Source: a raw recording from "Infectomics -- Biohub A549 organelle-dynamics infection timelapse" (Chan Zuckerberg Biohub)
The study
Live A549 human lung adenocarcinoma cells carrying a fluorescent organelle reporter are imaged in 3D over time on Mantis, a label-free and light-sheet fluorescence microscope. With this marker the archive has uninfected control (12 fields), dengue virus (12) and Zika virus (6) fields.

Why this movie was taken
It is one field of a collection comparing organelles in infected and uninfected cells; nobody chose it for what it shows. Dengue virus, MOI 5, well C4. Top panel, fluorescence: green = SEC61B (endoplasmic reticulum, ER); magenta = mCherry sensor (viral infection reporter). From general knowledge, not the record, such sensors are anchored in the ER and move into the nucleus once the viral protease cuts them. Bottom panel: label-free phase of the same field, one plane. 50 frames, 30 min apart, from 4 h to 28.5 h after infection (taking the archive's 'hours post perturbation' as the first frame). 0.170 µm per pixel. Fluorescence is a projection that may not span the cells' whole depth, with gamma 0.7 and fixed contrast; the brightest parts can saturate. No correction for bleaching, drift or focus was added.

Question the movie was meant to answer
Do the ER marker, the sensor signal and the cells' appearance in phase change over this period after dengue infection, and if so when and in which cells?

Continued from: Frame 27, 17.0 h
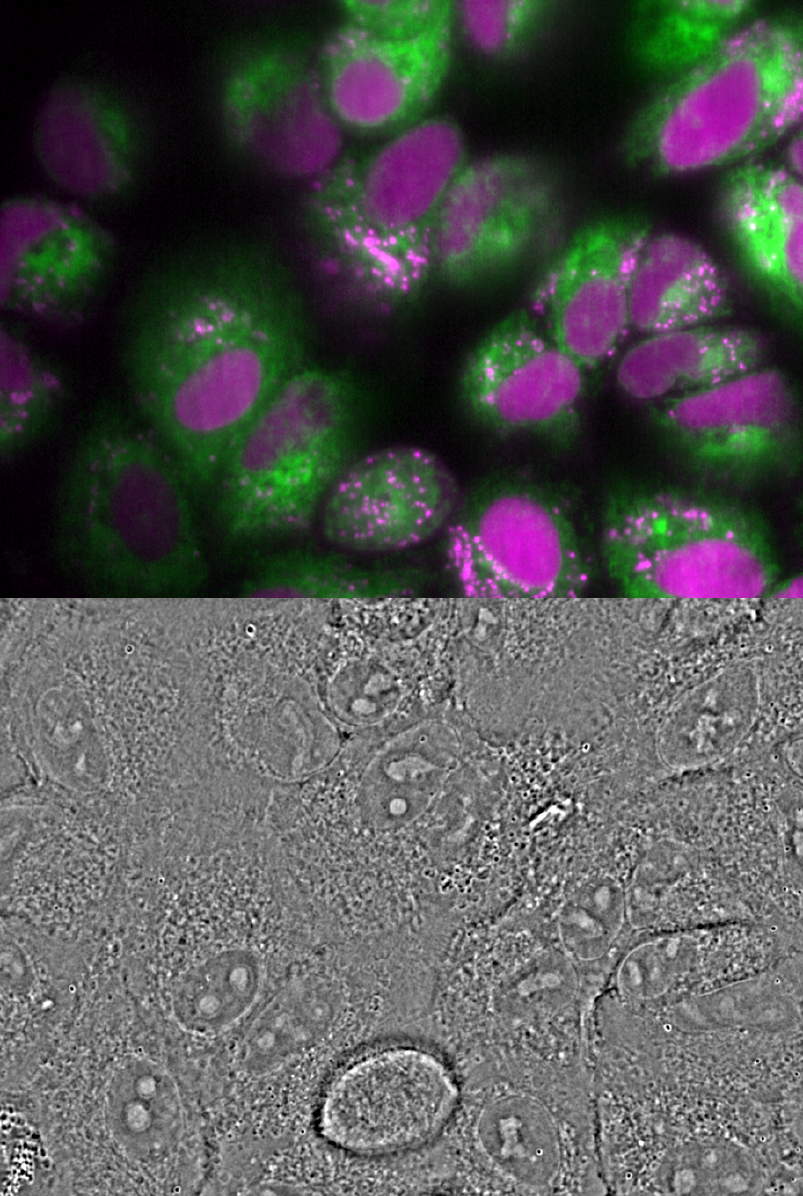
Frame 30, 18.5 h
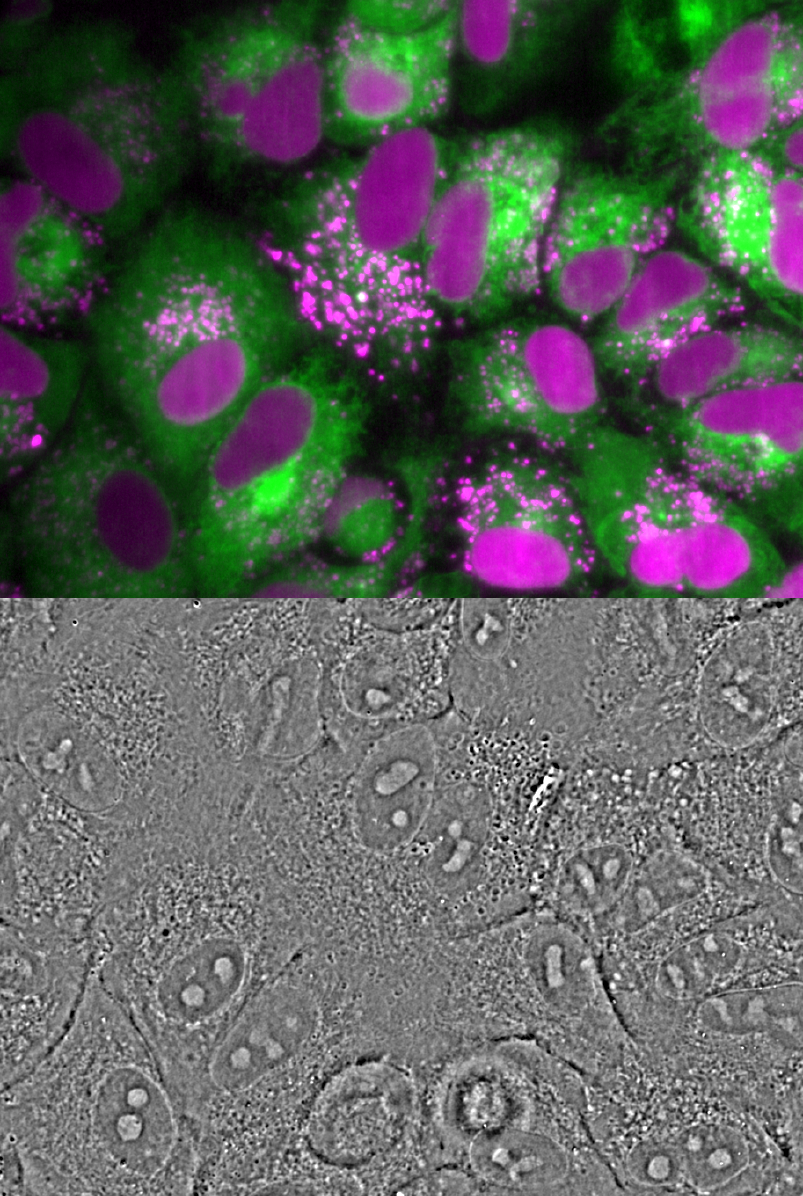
The rounded lower-centre cell has probably divided, supporting the mitotic entry suspected at 17 h. In phase, two bodies lie side by side by 17.5 h. The left one respreads by 18.5 h and confines mCherry to one compartment beside a compact SEC61B mass, as expected once a re-formed envelope can hold free sensor. Its partner stays round and coarsely granular, with no clear fluorescent counterpart; it may be a daughter out of focus or failing to respread. Death of one half is possible, and chromosomes were never visible.

The bright-ER cell left of centre is gathering its ER. Its SEC61B, previously spread along the cell, forms a dense mass against the nucleus by 18 h that is brighter and sharper at 18.5 h. Perinuclear ER concentration is how flaviviruses build their main replication sites in other work (PMC10754076), so viral remodelling is plausible here, though no viral marker reports it and the plane has changed.

The lower-right nucleus, indented since 16 h, now shows two rounded mCherry lobes, so its deformation has deepened although its SEC61B spot has not grown.

Elsewhere, nuclear mCherry persists and the lower-left nucleus remains among the dimmest. The sudden abundance of puncta and thin ER at 18.5 h mostly reflects a lower fluorescence focus.

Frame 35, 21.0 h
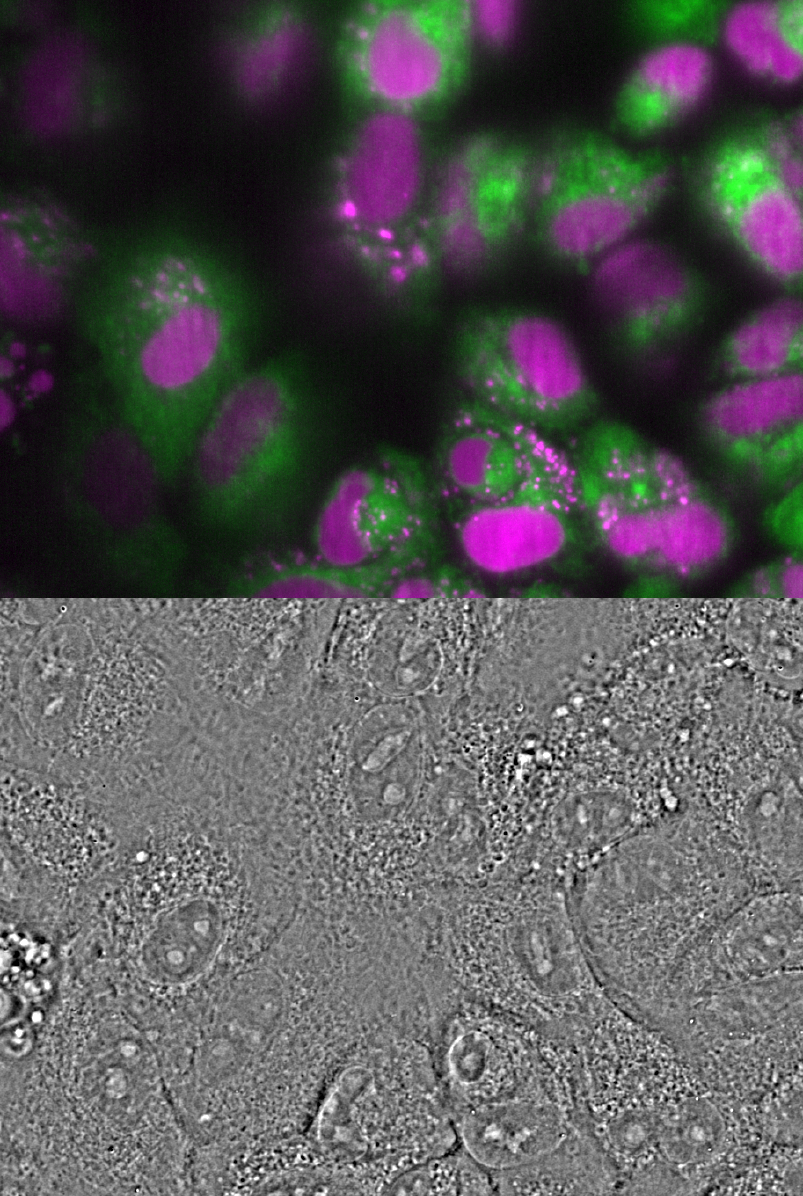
One cell at the left edge has probably died, the first likely death in this field. By 20 h phase shows it as a cluster of refractile blebs, and by 21 h mCherry lies in several separate rounded bodies. That suggests apoptotic fragmentation, although its cause is unproven and the remains could have drifted in.

Division continues despite nuclear sensor. An upper-right cell with strong nuclear mCherry rounds up by 19.5 h and is two bodies by 20 h; the daughters respread and confine mCherry to bright nuclei by 20.5 h, as expected once re-formed envelopes regain import. In an uninfected well of the same experiment, a dividing cell's daughters rebuild dark nuclei, so this mCherry is most likely protease-cut sensor and infection has not blocked mitosis here.

The granular partner of the earlier lower-centre division develops a small mCherry-filled nucleus beside an SEC61B mass by 20 h, so its death at 18.5 h now looks unlikely. Its sister's nucleus curves around a similar mass, perhaps ER and Golgi reassembling after mitosis. The lower-right nucleus regains a nearly single contour by 20.5 h, so its lobes at 18.5 h were a passing deformation, while the dense SEC61B mass in the bright-ER cell is still present then.

The gaps and lost puncta at 21 h reflect a higher fluorescence focus; phase shows a continuous sheet.

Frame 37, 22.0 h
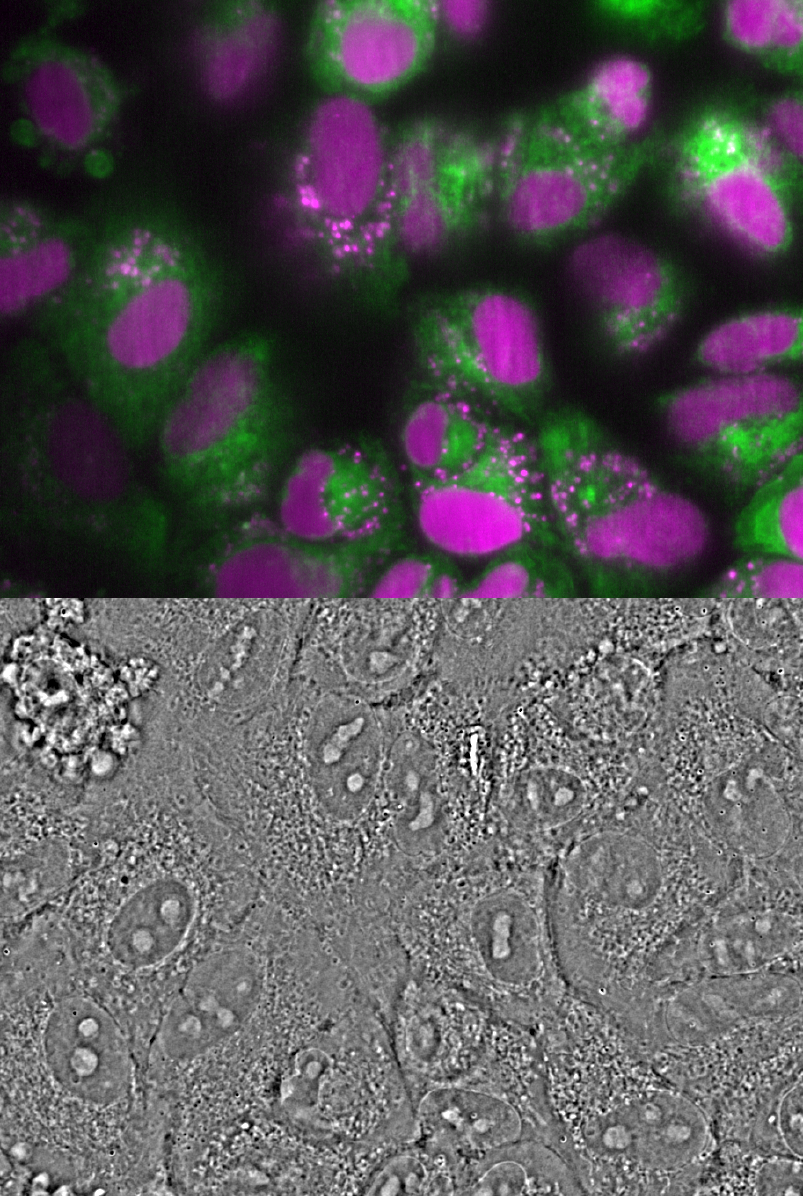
A second cell, at the upper left, is probably dying. It was still flat with a visible nucleus and nucleoli at 21 h and not obviously blebbing at 21.5 h, but by 22 h phase shows it contracted into a mass of refractile blebs. Several rounded blebs contain SEC61B, so ER has been pushed into them, while mCherry stays in one compact nucleus.

This fits early apoptotic blebbing, in which, in other cells, caspase-cleaved ROCK1 drives actomyosin contraction before the nucleus breaks up. Retained nuclear mCherry argues against mitotic rounding and an already leaky envelope. Its nucleus had not been among the brightest, so death does not simply track nuclear sensor, and a viral cause is unproven.

The earlier fragmented cell leaves view as the field shifts. Elsewhere, nuclei keep their mCherry and the lower-left one stays dim; the lower-right SEC61B spot persists. Returning puncta and sharper ER mainly reflect refocusing, while phase shows most cells intact.

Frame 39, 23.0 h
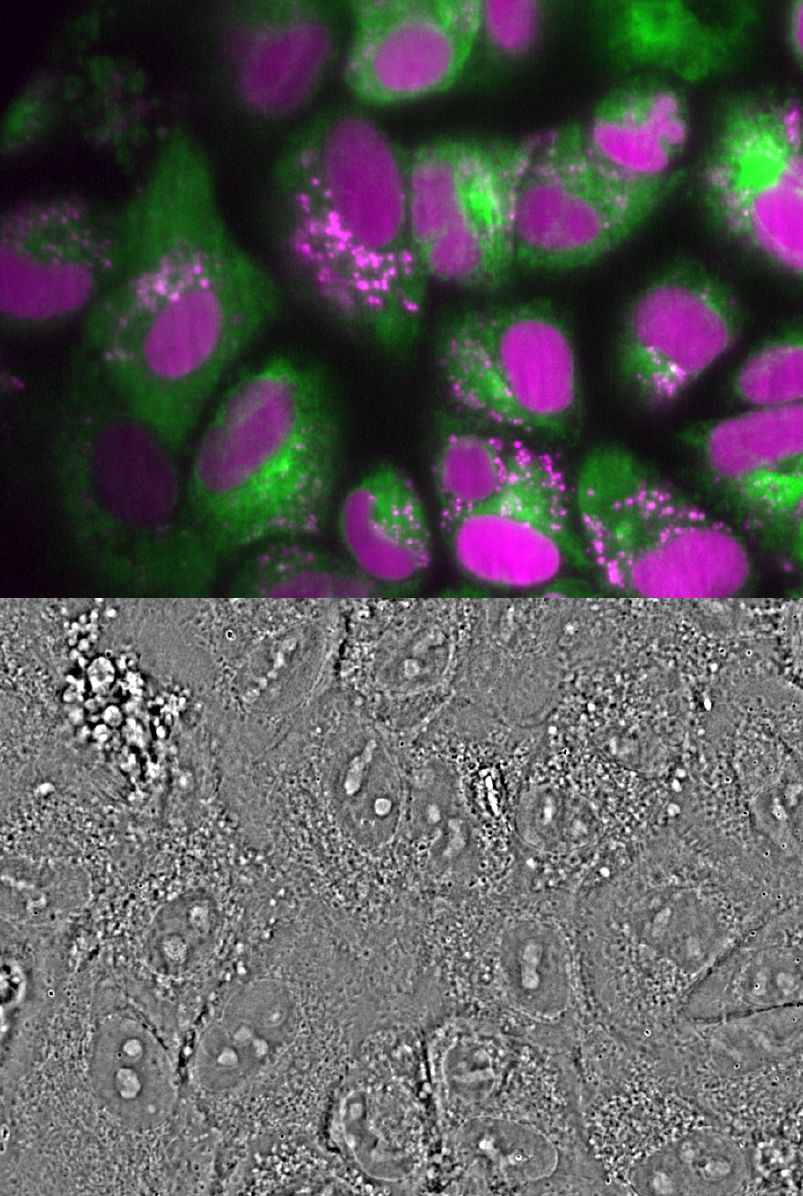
The dying upper-left cell has lost its nuclear compartment. Its compact mCherry nucleus, still present at 22 h, is gone by 22.5 h, while neighbouring nuclei stay visible despite softer focus. By 23 h phase shows loosely clustered round bodies, with only faint SEC61B and mCherry among them. The fast loss fits envelope and plasma-membrane failure releasing free mCherry, as in late apoptosis or secondary necrosis, although a nuclear remnant could lie outside the imaged depth.

Near the upper right, one nucleus with strong mCherry, almost certainly in a daughter of the division at 20 h, is losing its single contour. It is already constricted at 22 h and becomes a cluster of lobes wrapped around an SEC61B mass by 23 h. It still holds its sensor, and the cell remains spread but granular in phase, so envelope folding is as plausible as early fragmentation. The daughters of the 11.5 h division also passed through lobed nuclei about three hours after dividing and then smoothed, so mitosis rather than death could be the origin.

The SEC61B mass beside the right-edge nucleus persists and looks more compact at 23 h; ER gathering is possible, but saturation and refocusing limit that reading. Other nuclei keep their mCherry ranking, and returning puncta mainly reflect focus.

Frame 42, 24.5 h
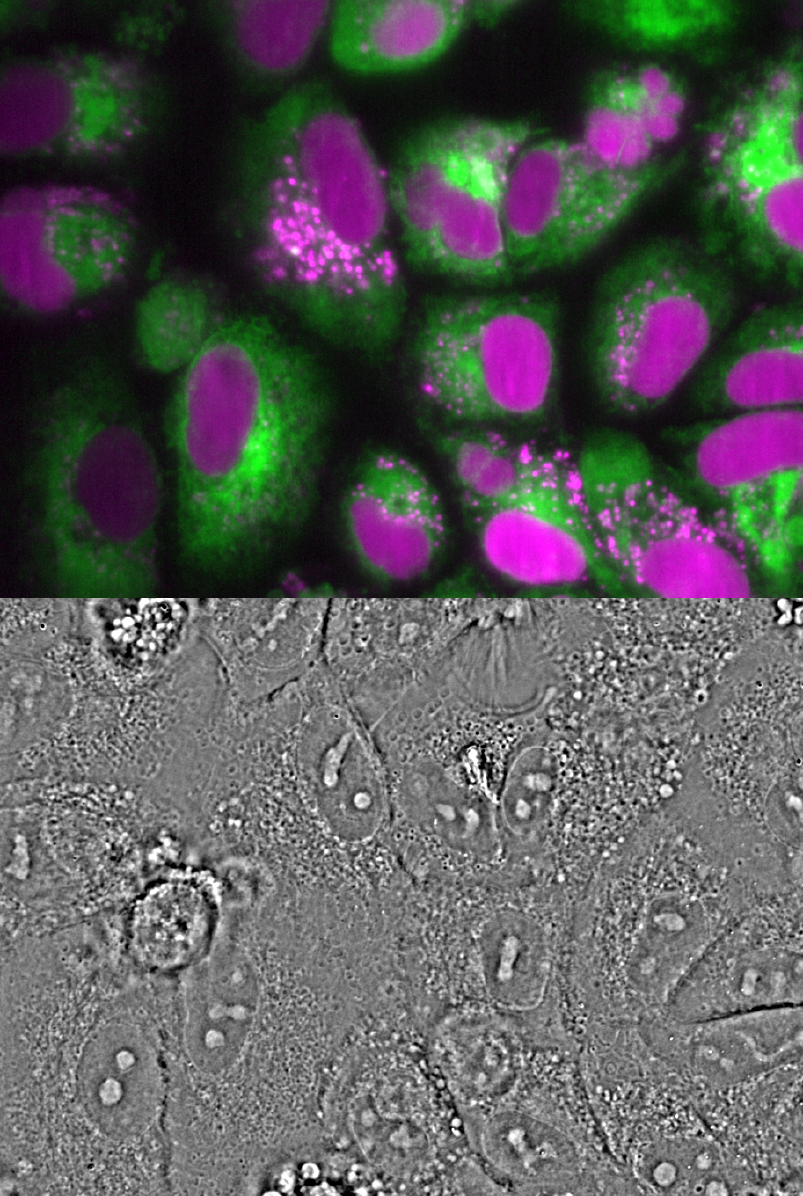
A third cell has probably died, next to the earlier upper-left death. The spread cell above the bright-ER cell contracts by 23.5 h into a ring of refractile blebs while still holding mCherry in a shrunken nucleus. By 24 h that pool and nearly all its puncta are gone, leaving dim, even SEC61B in a rounded body. This repeats the earlier order, probably apoptotic contraction and then membrane failure, although a lower focus could miss a nucleus in a taller cell. Its nuclear mCherry was only moderate, so sensor level still does not predict death.

Death is no longer confined to the left. At the upper right edge a cell with a strong mCherry nucleus, possibly the sister of the lobed cell, is bordered by blebs at 23.5 h and only refractile bodies remain in view by 24 h. Another bleb cluster appears at the lower edge by 24.5 h. Both lie at the border, so drift is possible.

The upper-right lobed nucleus has separated further into several rounded mCherry-filled bodies. Simple folding now looks less likely than fragmentation or micronucleation, but each body retains sensor and phase shows no matching bleb cluster.

A compact mCherry body beside the upper-left debris at 23.5 h suggests that cell's nuclear remnant may have persisted. The dense SEC61B mass in the bright-ER cell is still beside its nucleus, so that ER gathering is lasting. Most other nuclei keep their mCherry.

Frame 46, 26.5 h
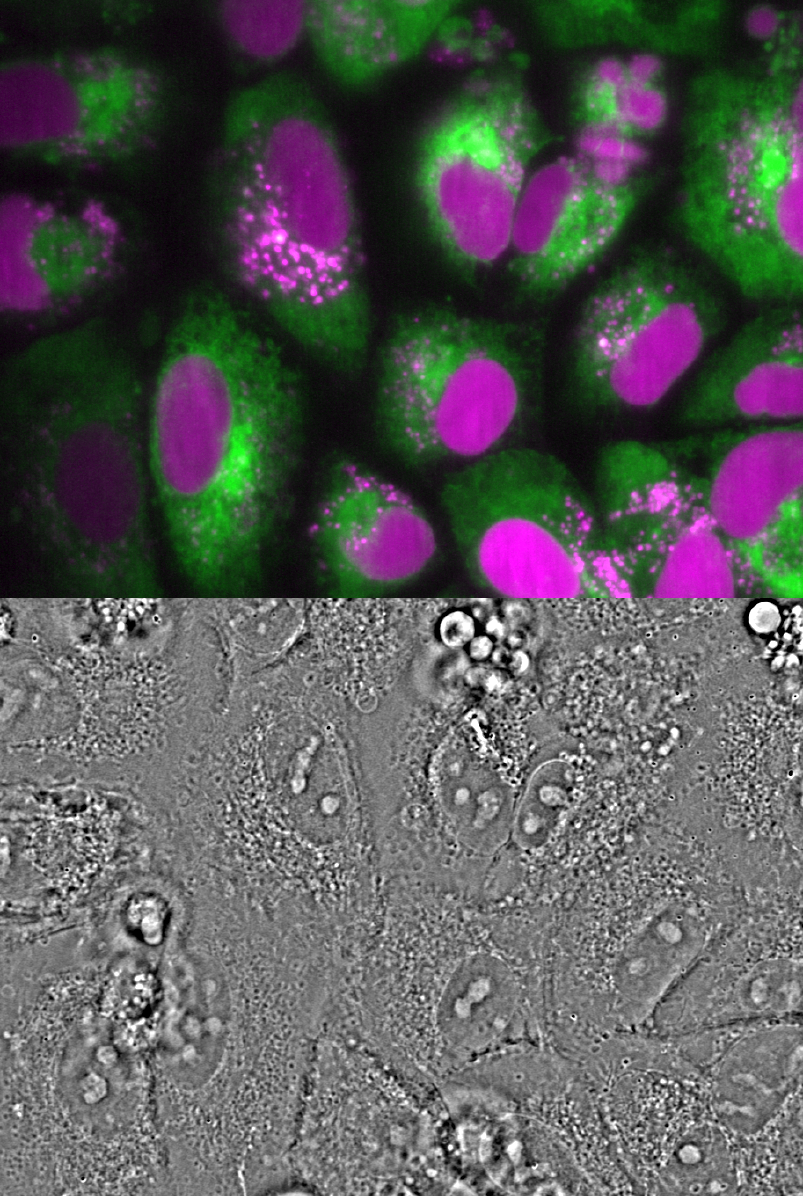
Cell death is spreading and its remains are breaking up, while most of the sheet survives. The third dead cell kept a dim SEC61B-lined body until 25.5 h, then nearly lost it by 26 h. In phase it is now loose refractile debris over its neighbours, as expected when a dead cell disintegrates or detaches.

The granular daughter of the 17.5 h division has probably died at lower centre. Its small, lobed mCherry nucleus fades within half an hour by 25 h, and the body, round since birth, becomes raised and coarsely refractile in phase. The strongly mCherry-filled nucleus beside it persists, so focus alone is a poor explanation. A separate bleb cluster holding SEC61B and mCherry enters at the upper edge, possibly as drifting debris.

The upper-right nuclear bodies briefly lose their sensor. At 25.5 h mCherry forms a diffuse halo around the cell's sharp SEC61B mass while neighbouring nuclei stay crisp; by 26 to 26.5 h it is back in separate bodies. Transient envelope rupture followed by re-import would explain this and would mean the cell is still alive, although bodies lifted out of focus could look similar. The folded nucleus below the bright SEC61B cap smooths into one oval by 26.5 h. Survivors keep their mCherry ranking, so sensor level does not explain who dies.

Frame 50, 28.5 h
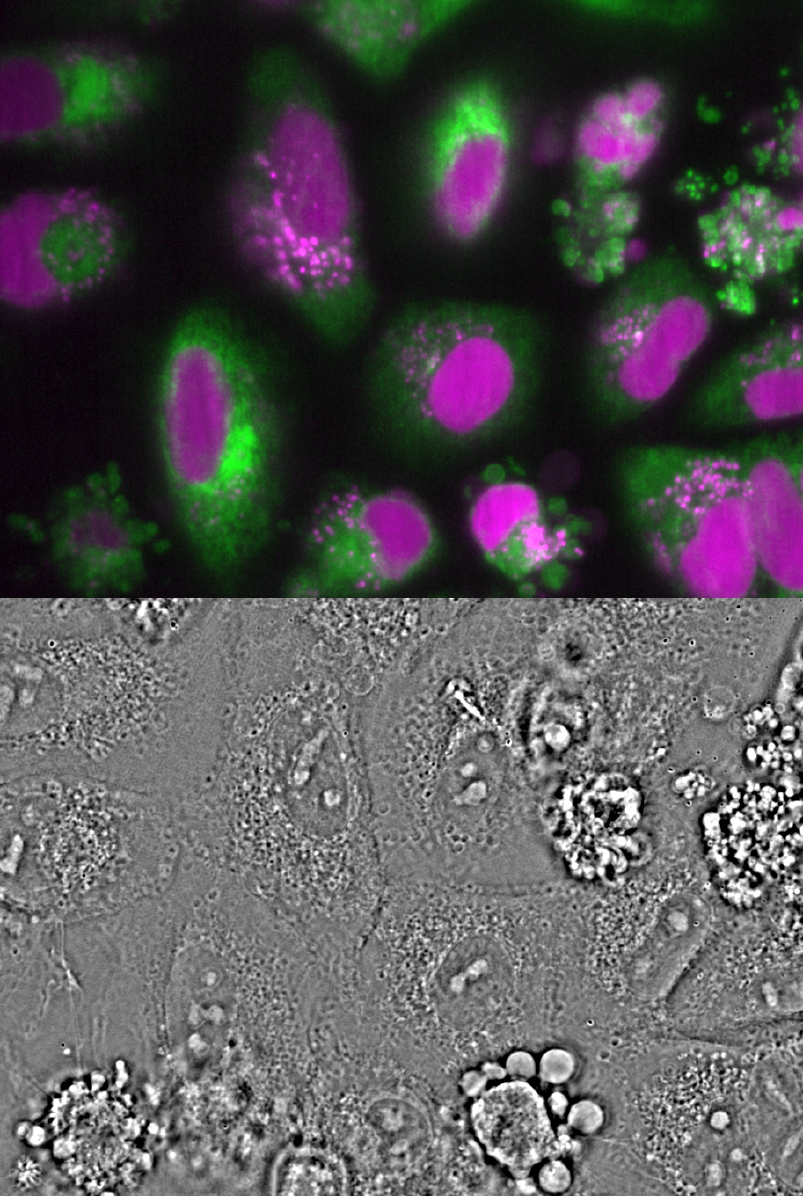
Death accelerates sharply, with four more cells blebbing within two hours. The neighbour of the bright SEC61B-capped cell and the upper right-edge cell do so by 27 h, the lower-left cell by 27.5 h, and the cell with the brightest lower-centre nucleus between 28 and 28.5 h. Each was spread shortly before, then contracts into refractile blebs, many outlined by SEC61B, as expected when apoptotic actomyosin contraction pushes fragmented ER outward. I found no comparable bleb clusters in three uninfected fields imaged the same way, so infection is the likeliest cause.

Nuclear mCherry is nearly lost at once in the first cell but stays compartmentalised in the newest, so membrane failure follows contraction at different delays. These deaths include both the dimmest and one of the brightest nuclei. The dimmest belonged to a cell with little sensor from the start, so low signal need not mean low infection. In the brightest cell, peripheral ER opens into a coarse mesh from 27 h, at least 1 h before it blebs, possibly ER stress or vacuolation.

The upper-right nuclear bodies regroup and retain sensor. Most survivors keep intact mCherry-filled nuclei. Their ER is not uniformly rearranged, but several, including the bright-ER and SEC61B-capped cells, keep a dense mass beside the nucleus. Widespread sensor conversion followed by late death fits dengue infection; imaging alone did not produce either in uninfected cells.

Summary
Dengue translates its polyprotein at the ER, where the viral protease also cuts the ER-anchored sensor and frees mCherry to enter the nucleus. At 4 h the A549 cells form a spread sheet with SEC61B-lined envelopes, mostly dim nuclei, and sensor in a faint ER-like pool plus bright puncta, probably lysosomal. Nuclear mCherry rises in the fastest cells by 6.5–8.5 h, in many from about 10 h, and fills nearly all nuclei by 14.5–17 h. The diffuse cytoplasmic pool is stable until about 11.5 h and loses more than half its signal by 18.5 h, so precursor disappears as product appears. Puncta thin out but persist, so they are probably a stored pool.

The sheet still divides at 11.5 h, about 17.5 h and 20 h. Death appears from 20–22 h and accelerates after 26.5 h. Dying cells contract into refractile blebs, many containing SEC61B, and several then lose nuclear mCherry, probably apoptotic contraction followed by membrane failure. Most remaining cells are still spread at 28.5 h, with mCherry confined to their nuclei.

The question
Yes for sensor and phase; only partly for the ER. Three uninfected fields keep dim nuclei and a steady diffuse sensor pool and show no comparable bleb clusters, so leakage or imaging stress is unlikely. Onset also matches a published dengue ER sensor, about 8 h with half-maximum near 14 h (PMC9640912). Cells differ: the central nucleus plateaus by 15.5 h, the bright-ER nucleus is still rising at 26.5 h, and the lower-left one levels off by 15.5 h at about a quarter of the central signal, in a cell with little sensor to begin with. Phase shows a mainly intact sheet until 20 h, then about ten blebbing cells or clusters by 28.5 h, some at the borders. A dengue field without the sensor also shows dying cells by 18.5 h, so the sensor is not needed for death. SEC61B does not reorganise uniformly, but dense juxtanuclear masses form in several cells; the bright-ER cell keeps one from 18 h to the end, whereas the lower-right one shrinks by 16.5 h. SEC61B becomes modestly more concentrated in both dengue fields with the sensor and not in controls. This fits viral ER gathering (PMC10754076), but the dengue field without the sensor shows no clear trend, and death and saturation confound it. Focus shifts (7, 17, 21 h), shared with uninfected wells, make fine ER and puncta changes unreliable.

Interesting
1. A cell with strong nuclear mCherry divides (19.5–20.5 h), and its daughters regain bright nuclei, whereas daughters in an uninfected well have dark ones. Infection probably does not block mitosis, but it may spoil the outcome: one daughter's nucleus breaks into bodies, its sister probably blebs by 23.5 h, and one daughter of the 17.5 h division dies by 25 h. The divisions are clear; the poor outcome rests on few cells. Comparing daughter fates with uninfected divisions, with NS3 or dsRNA staining, would test this.

2. Death does not follow sensor level: by 28.5 h both the dimmest and one of the brightest nuclei belong to blebbing cells. Sensor supply partly explains this, so nuclear signal should be divided by each cell's starting sensor. Stress responses or signals from dying neighbours may also matter. Live caspase and membrane-permeability dyes, a caspase inhibitor and a viral RNA readout would help.

3. The upper-right daughter nucleus is constricted at 22 h, splits into rounded bodies, seems to spill its sensor at 25.5 h and holds it again by 26.5 h. This could be micronucleation with envelope rupture and repair, or slow apoptotic fragmentation. The shape change is clear; the spill could be focus. DNA and lamin labels with caspase imaging would separate them.

